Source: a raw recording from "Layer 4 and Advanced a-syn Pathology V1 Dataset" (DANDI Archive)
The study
Alpha-synuclein preformed fibrils, which seed Lewy-like aggregates, were injected into mouse primary visual cortex (V1). Neuronal calcium was then imaged in vivo, in layer 4 at 3-6 months and in Thy1-jRGECO1a mice at an advanced stage, 11-13 months after injection.

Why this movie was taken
It is one of many recordings in the collection, not chosen for what it shows, and may be uneventful. It is a spontaneous activity run in live Thy1-jRGECO1a mouse 1226, V1, 13 months after injection; the file does not say whether this mouse got fibrils or was a control. Two-photon imaging of jRGECO1a, a red calcium indicator in excitatory neurons, brighter when they fire; it does not label aggregates. Left: fluorescence, fixed contrast. Right: same field, dF/F above each pixel's 30th percentile in this clip, black 0% to white +28%; fine speckle is noise, embossed edges are tissue motion. Raw rate 10 frames/s, 4 averaged per frame (0.4 s); 150 frames, 0-59.6 s, an excerpt (raw frames 113-712 of 3000). Rigidly aligned, smoothed in time and space; bleaching not corrected. Scale not recorded; the picture may be rotated or mirrored.

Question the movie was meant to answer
What spontaneous calcium activity, if any, do excitatory neurons in this V1 field show, and where and when?

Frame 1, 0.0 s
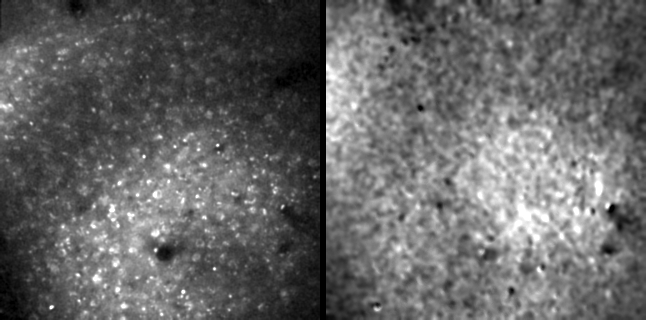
This is a patch of mouse primary visual cortex in which excitatory, mostly pyramidal, neurons express jRGECO1a. Action potentials open voltage-gated calcium channels; calcium binds the indicator, which brightens within tens of milliseconds and fades over several hundred (half-decay about 0.4 s in mouse V1, PMC4846379), so each 0.4 s frame blurs a burst into one event. Neurons here excite one another locally and are restrained by unlabelled interneurons, and without a stimulus, cortex typically alternates between sparse firing and shared population events. The recording asks how much of this remains at 13 months, though this mouse may be a control.

Labelled somata crowd the brighter part of the field, some as rings because the indicator is largely kept out of the nucleus. The smallest steady puncta may be processes or indicator accumulated in lysosomes, which is known for this mouse line (PMC6181368). A blood vessel probably makes the round unlabelled hole among them.

The tissue already appears mildly active: dF/F is raised diffusely across the central neuropil and at one edge, which suggests shared input, although unbleached indicator or slow focal drift could contribute. Within the central patch, a bright focus and a thin straight streak could be an active neuron with a filled dendrite. The streak, however, follows a permanently bright line in the tissue and has a dark flank, so a small sideways shift is the likelier cause. Paired bright-dark spots likewise reflect movement, not firing.

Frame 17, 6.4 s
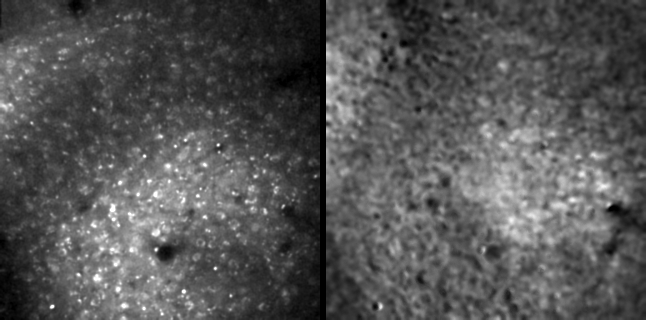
The excitatory tissue opens with a brief field-wide brightening and then subsides. Total fluorescence climbs about 2.5% from 0 to 0.8 s and falls about 4% by 2.4 s, in every region measured. That pace would suit a small shared calcium event in many axons and dendrites, but the tissue slides sideways between 0.4 and 1.6 s, so movement may contribute. The thin straight streak lasts until 0.8 s and goes as the tissue shifts, as a displaced bright process would. A few soma-sized spots in the central patch stand out most at 0.8-1.2 s and mostly fade by 2-3 s; the pace is compatible with brief bursts in a few neurons, but they barely exceed the speckle and coincide with the shift.

The diffuse central signal behaves differently, dimming gradually while staying above the surrounding tissue at 6.4 s. A single calcium event should clear from jRGECO1a faster, so either asynchronous firing in many out-of-focus axons and dendrites is waning, or the indicator is bleaching or the focal plane settling. The raised patch at the tissue edge also weakens, which fits a shared cause without separating these. Grainy clusters beside the edge vessel persist without clear flashes, so they probably reflect displacement more than firing.

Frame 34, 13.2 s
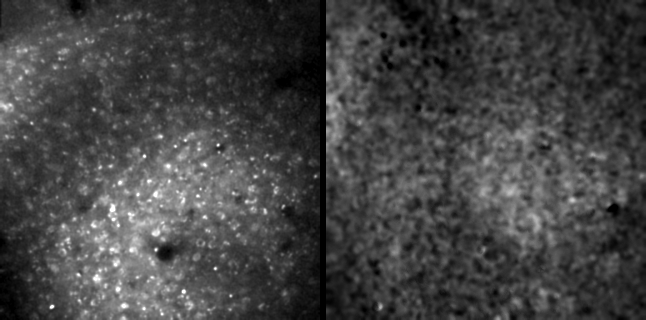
The labelled neurons show no clear coordinated burst over these seven seconds; the network stays in a sparse or quiet state while the diffuse central signal keeps sinking. Its decline is gradual from 6.4 to 13.2 s, without a fresh rise that would mark a new wave of calcium entry. Small bright grains among the somata mostly change no more than the flicker between frames, and a faint ring at 13.2 s could be one active soma, but a single noisy appearance cannot establish that.

A decay this slow now looks less like calcium clearance after a burst. Bleaching alone should lower dF/F more evenly across the tissue, whereas this patch has a boundary. The dark imprint around the central vessel also weakens by 13.2 s, so the tissue is probably settling toward its usual focal position. Waning asynchronous firing in the neuropil remains possible, but is now the weaker explanation.

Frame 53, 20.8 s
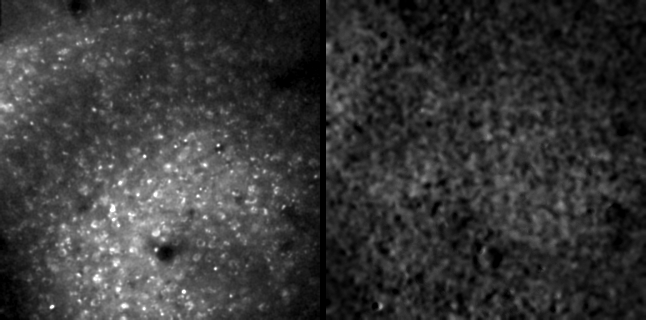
The excitatory neurons still produce no convincing somatic or population calcium event, and the last of the diffuse central signal drains away. That patch stays distinct until about 16.8 s, then sinks until it barely stands out at 20.8 s. No soma brightens and decays over successive frames as a burst would; the few lasting grains sit beside vessels or fixed bright spots, as displacement would produce.

The rest of the field dims too, so part of the loss is common to the tissue. Uniform bleaching should also dim the fixed bright puncta, yet over these 21 s they keep their brightness above their surroundings to within about 3%, while the diffuse signal around them loses about a tenth. The loss therefore lies mainly in the diffuse signal. Waning neuropil activity or fading out-of-focus fluorescence fits that, unless slow refocusing has offset bleaching of the puncta.

The tissue does not simply settle: the dark imprint beside the central vessel returns from 15.6 s while the one at the lateral vessel shrinks, so the tissue moves unevenly, or the vessels change calibre.

Because dF/F is measured against each pixel's own low values, this dark state means near baseline, not silent. Sparse single spikes could go undetected.

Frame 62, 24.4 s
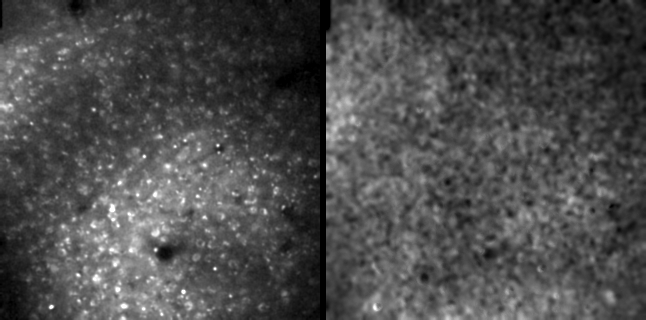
The excitatory network may now be entering a shared active state. After a slight rise at 21.6-22.0 s, diffuse dF/F climbs steeply from 23.2 s and is still rising at 24.4 s, when fluorescence averages about 5% above its level at 20.8 s. Bleaching cannot raise fluorescence, and a rise over about a second fits calcium entering many axons and dendrites at once. The increase is strongest, about 10%, in the labelled tissue at the lateral edge and along the edge beyond the central vessel, and weaker in the centre and in the dim tissue on the far side, so it does not simply revive the earlier central patch. In mouse V1, neuropil fluctuations are known to be shared over at least 200 µm (PMC5519560).

Movement is a serious rival. After some ten seconds of near stillness the tissue starts shifting from about 21.6 s, and the grain looks embossed at 23.2 s, so a focal change could brighten regions. At 24.4 s, though, the fixed bright puncta are within about 2% of their earlier contrast, so the rise is added diffuse signal rather than brighter illumination, and nothing suggests a large defocus. Movement and activation may also be linked: spontaneous fidgets recruit neurons across mouse visual cortex (PMC9512619).

Single-cell evidence is thin: the most persistent grain splits into a pair, as a displaced punctum would, and one soma-sized spot at 24.4 s is only a candidate. Whether the signal decays over the next second or so should help decide.

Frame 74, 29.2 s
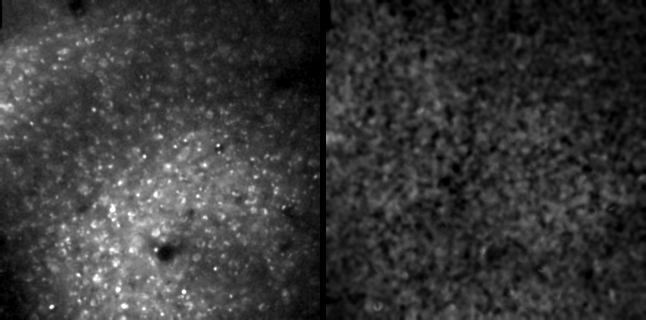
The shared signal peaks and drains in two steps, without recruiting clearly resolved cells. The first rise tops out at 24.4-24.8 s and most of it is lost by 26.0 s, last at the lateral edge, where a bright patch persists at 25.2 s and shrinks to a rim. The fast fall suits calcium being pumped out of many axons and dendrites after a brief population event. The signal then holds and rises again slightly, by about 1%, to a second, smaller peak at 28.0-28.4 s before dropping to the level of 20.8 s by 29.2 s, though weak dF/F still covers much of the neuropil. The second step could be a weaker wave of shared firing.

The tissue is moving too, more so in the second step. The grain is embossed at 26.0 s, a bright crescent forms beside the central vessel from 26.8 to 28.4 s, and a cluster of soma-sized dark spots lasts several seconds, probably cells shifted out of focus. Individual bright puncta also change brightness unequally at 27.6-28.4 s, more than at the first peak, as a focal shift would make them. The first peak therefore remains plausible as modest cortical activation around a movement, while the second could be largely movement. The candidate soma of 24.4 s shows no sustained transient, so I drop it.

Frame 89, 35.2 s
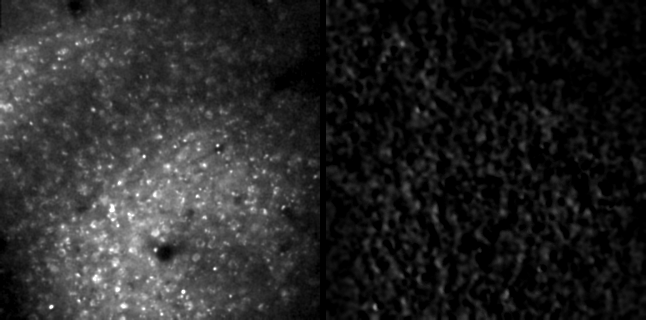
The excitatory network slides to its quietest level so far, with no resolved cell firing a burst. Weak dF/F still covers much of the neuropil at 29.6 s, lingers to one side of the central vessel through 31.2 s, and falls clearly by 32.0 s. That is too slow for one calcium transient to clear, so waning asynchronous firing, bleaching or focal resettling probably contributes.

The tissue jolts from 29.6 s, embossing somata across the field by 30.4 s, and partly recovers by 31.2 s. This jolt brings no widespread brightening, so in-plane movement alone does not readily reproduce the rise at 23-24 s; that modestly favours activation or an axial shift there. A second displacement, of similar size, sets in at 33.2 s and holds to 35.2 s, with less than a 1% rise in the diffuse signal as it begins; the streaky grains between dark gaps then look like shifted tissue rather than active cells. Near-baseline dF/F still leaves room for undetected single spikes.

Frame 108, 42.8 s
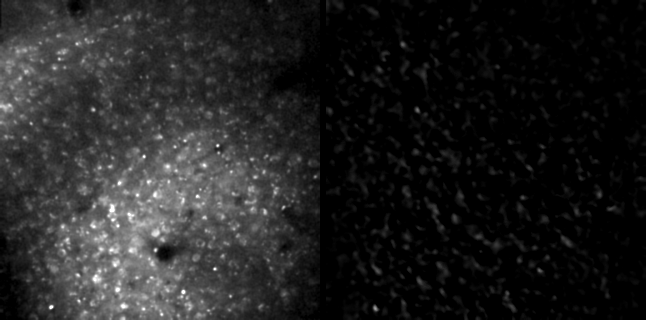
One excitatory neuron fires a resolvable burst while the network around it stays near baseline. A soma-sized spot beyond the central vessel begins to brighten at about 40.4 s, peaks at 41.2-41.6 s some 15% above its surroundings, and has lost more than half of that by 42.8 s. It lies on a faintly labelled cell body and remains after tissue shifts are removed, as a single bright spot without a dark partner, so displacement is an unlikely cause. The abrupt rise and slower fall fit calcium entering during a short train of spikes and then being pumped out; a single spike would probably be too brief and small to last this long. Its neighbours show nothing similar, which is what sparse firing in a lightly driven cortex looks like.

The neuropil carries at most a faint, even haze around the central vessel at 37.6-39.2 s, which thins by 40.4 s and is barely above the flicker. At 42.8 s the tissue is darker still, and most remaining grains are short streaks sharing one slant. Independent neurons would not fire in a common orientation, so those are probably a small shift of the tissue.

Slow bleaching probably adds to the darkness: pixels falling below their own 30th percentile are shown as black, so weak calcium signals become harder to see from here on. Apart from this one cell, the quiet is a limit on detectable bursts, not proof of silence.

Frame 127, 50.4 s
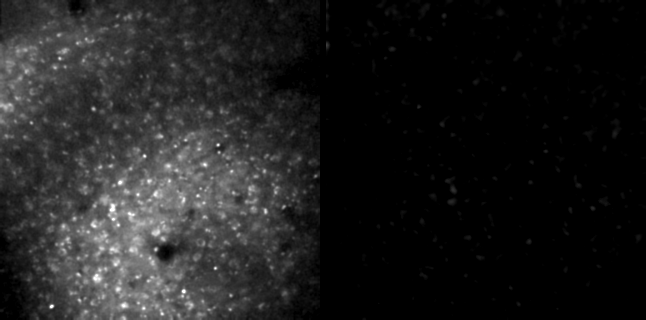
The active neuron of 41 s recovers, and the excitatory network settles at the lowest dF/F so far. That cell stays about 5% above its surroundings, with a small second hump near 44.4 s, and is back at baseline by 46.4 s; the tail could be a few further spikes or the last of its calcium being cleared. No population event occurs and no other soma clearly brightens and decays. A faint, field-wide increase at 45.2 s is gone by 46.4 s. It is about as strong as the haze at 42.8 s and comes with streaked tissue texture, so I would not read it as a shared calcium event.

The streaks change their common slant, from one diagonal at 42.8 s to nearly the opposite one at 49.2 s. That fits tissue being nudged in different directions, probably by breathing or small body movements, better than independent firing. A small cluster of faint spots near the fixed bright puncta, on the near side of the central vessel, stands out at 50.4 s, but its shape varies between frames and displacement could explain it.

The labelled somata remain plainly visible, so the neurons and their indicator have not disappeared. Most pixels now lie near or below their own reference level, consistent with slow bleaching added to low activity; weak firing could be hidden.

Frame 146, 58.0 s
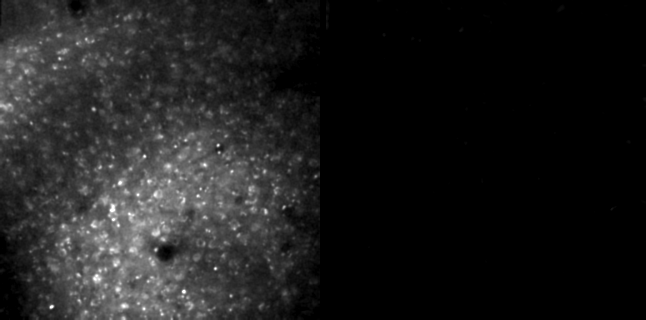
The excitatory neurons stay quiet, with no population event and no soma that rises and decays over successive frames. The faint cluster of 50.4 s is barely present at 51.6 s and gone by 52.8 s, so it stays unconfirmed. Faint grains in the dim tissue at 52.8 s do not persist. A spot at 54.4 s sits on a fixed bright punctum during an alignment shift, so displacement explains it better than firing.

By 58.0 s almost every pixel lies below its own reference, while the ring-shaped somata and central vessel look unchanged. Since 20.8 s the fixed bright puncta and the diffuse signal around them have lost the same fraction, about 11%, as bleaching of all the indicator would produce. Bleaching on top of low activity therefore probably accounts for the darkness; small calcium signals could be hidden.

So far the burst near 41 s is the clearest firing of a single neuron, and the diffuse rise at 23-24 s remains the best candidate for shared activation, though movement could mimic it. The quiet cannot be attributed to alpha-synuclein without knowing this mouse's treatment.

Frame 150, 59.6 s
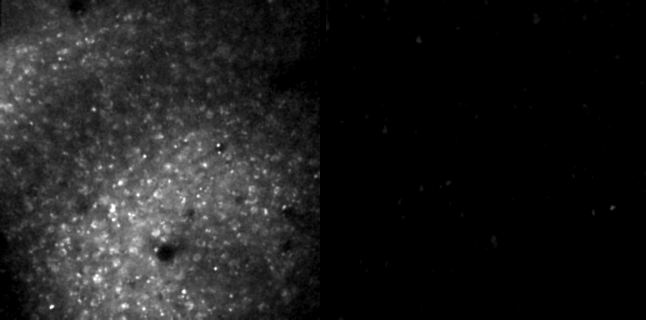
The excitatory neurons finish the excerpt near baseline, with no shared brightening of the neuropil and no soma showing a burst-like rise and decay. One small spot gains dF/F in steps from 58.0 to 59.6 s. It lies beside a fixed bright punctum at the margin of a small lateral vessel, where a slight shift of tissue or vessel wall would raise dF/F. The same spot had swelled at about 56.4 s and dimmed by 57.6 s, and its contrast has swung both above and below its usual level all through the minute, so drift or vessel-wall movement explains it much better than firing, which should only add signal.

Faint soma-sized grains scatter across the field only at 59.6 s, when the fluorescence also turns grainier, so they are probably noise, less smoothed at the end of the clip, rather than many neurons firing. The ring-shaped somata keep their places and appearance, so the neurons remain in view, and sparse single spikes could still go unseen.

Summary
Excitatory V1 neurons carry jRGECO1a, which brightens when spikes let calcium in and dims as calcium is cleared. Local excitation and unlabelled interneurons together set whether firing stays sparse or becomes shared. The field brightened by about 2.5% to 0.8 s and lost this by 2.4 s, while the tissue shifted. Diffuse dF/F, high at first in the central neuropil and at the lateral edge, then sank over about 20 s, too slowly for one calcium transient; fixed bright puncta kept their contrast, so the loss was mainly in the diffuse signal. From 23.2 s diffuse fluorescence rose, peaking about 5% above its earlier level at 24.4-24.8 s, mostly fell by 26.0 s, rose slightly again to 28.4 s, and faded by about 32 s. Tissue moved throughout this episode; a jolt from 29.6 s brought no similar brightening. At 40.4-41.2 s one neuron beyond the central vessel brightened by about 15% and recovered over several seconds. Otherwise the network stayed near baseline from 35 s. By 50-60 s most pixels lay below their own reference, probably through bleaching, since puncta and surroundings had dimmed equally after 20 s. Ring-shaped somata remained visible throughout, so the cells had not left the focal plane.

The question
The movie shows sparse activity: one clear single-neuron burst, peaking at 41.2-41.6 s, and one probable but unproven shared event. The shared event is the diffuse neuropil rise at 23.2-24.8 s, strongest at the lateral edge and beyond the central vessel; the smaller rise at 28 s is more likely mixed with movement. Bright puncta were about as sharp at the first peak as before it, which modestly favours activation, but an axial shift is not excluded. The brief spots and field-wide rise at about 1 s are weaker candidates. No other neuron gave a convincing burst, although the same search found many in this mouse's grating run a month earlier. Bleaching, noise and the 30th-percentile reference could still hide single spikes, so silence is not shown. Without this mouse's treatment, nothing here can be attributed to alpha-synuclein.

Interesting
First, the early diffuse signal had a boundary and outlasted any single transient, while puncta did not dim. It could be waning asynchronous neuropil firing, or out-of-focus fluorescence fading and the focus settling early in the run, since the clip starts about 11 s into it (about even). Detrending the full 3000 frames and checking whether bounded patches recur without axial shift would test this; another run in this mouse does show bounded diffuse rises of several seconds.

Second, the 23-24 s rise followed the onset of tissue movement by one to two seconds. It may reflect arousal- or fidget-linked activation, known in mouse visual cortex (PMC9512619), or axial motion, which can mimic calcium signals (PMC7318612); I lean towards activation, with low to moderate confidence. Simultaneous running and pupil recording, with a calcium-insensitive reference fluorophore, would separate them.

Third, one neuron burst alone at 41 s while its neighbours and neuropil stayed quiet. That fits sparse firing with strong local restraint, or a cell driven by input the others lack. Its recurrence elsewhere in the run, alone or with partners, would tell.

Fourth, many small bright puncta stayed steady while the diffuse signal around them rose and fell. They may be lysosomal indicator, known for this mouse line (PMC6181368), or processes and small somata that stayed quiet; lysosomal storage is moderately likely for the smallest. LAMP1 staining would test this, and phospho-synuclein staining with treatment records would show whether their number follows pathology. If they store indicator, they would add steady fluorescence and dilute the dF/F of nearby cells.

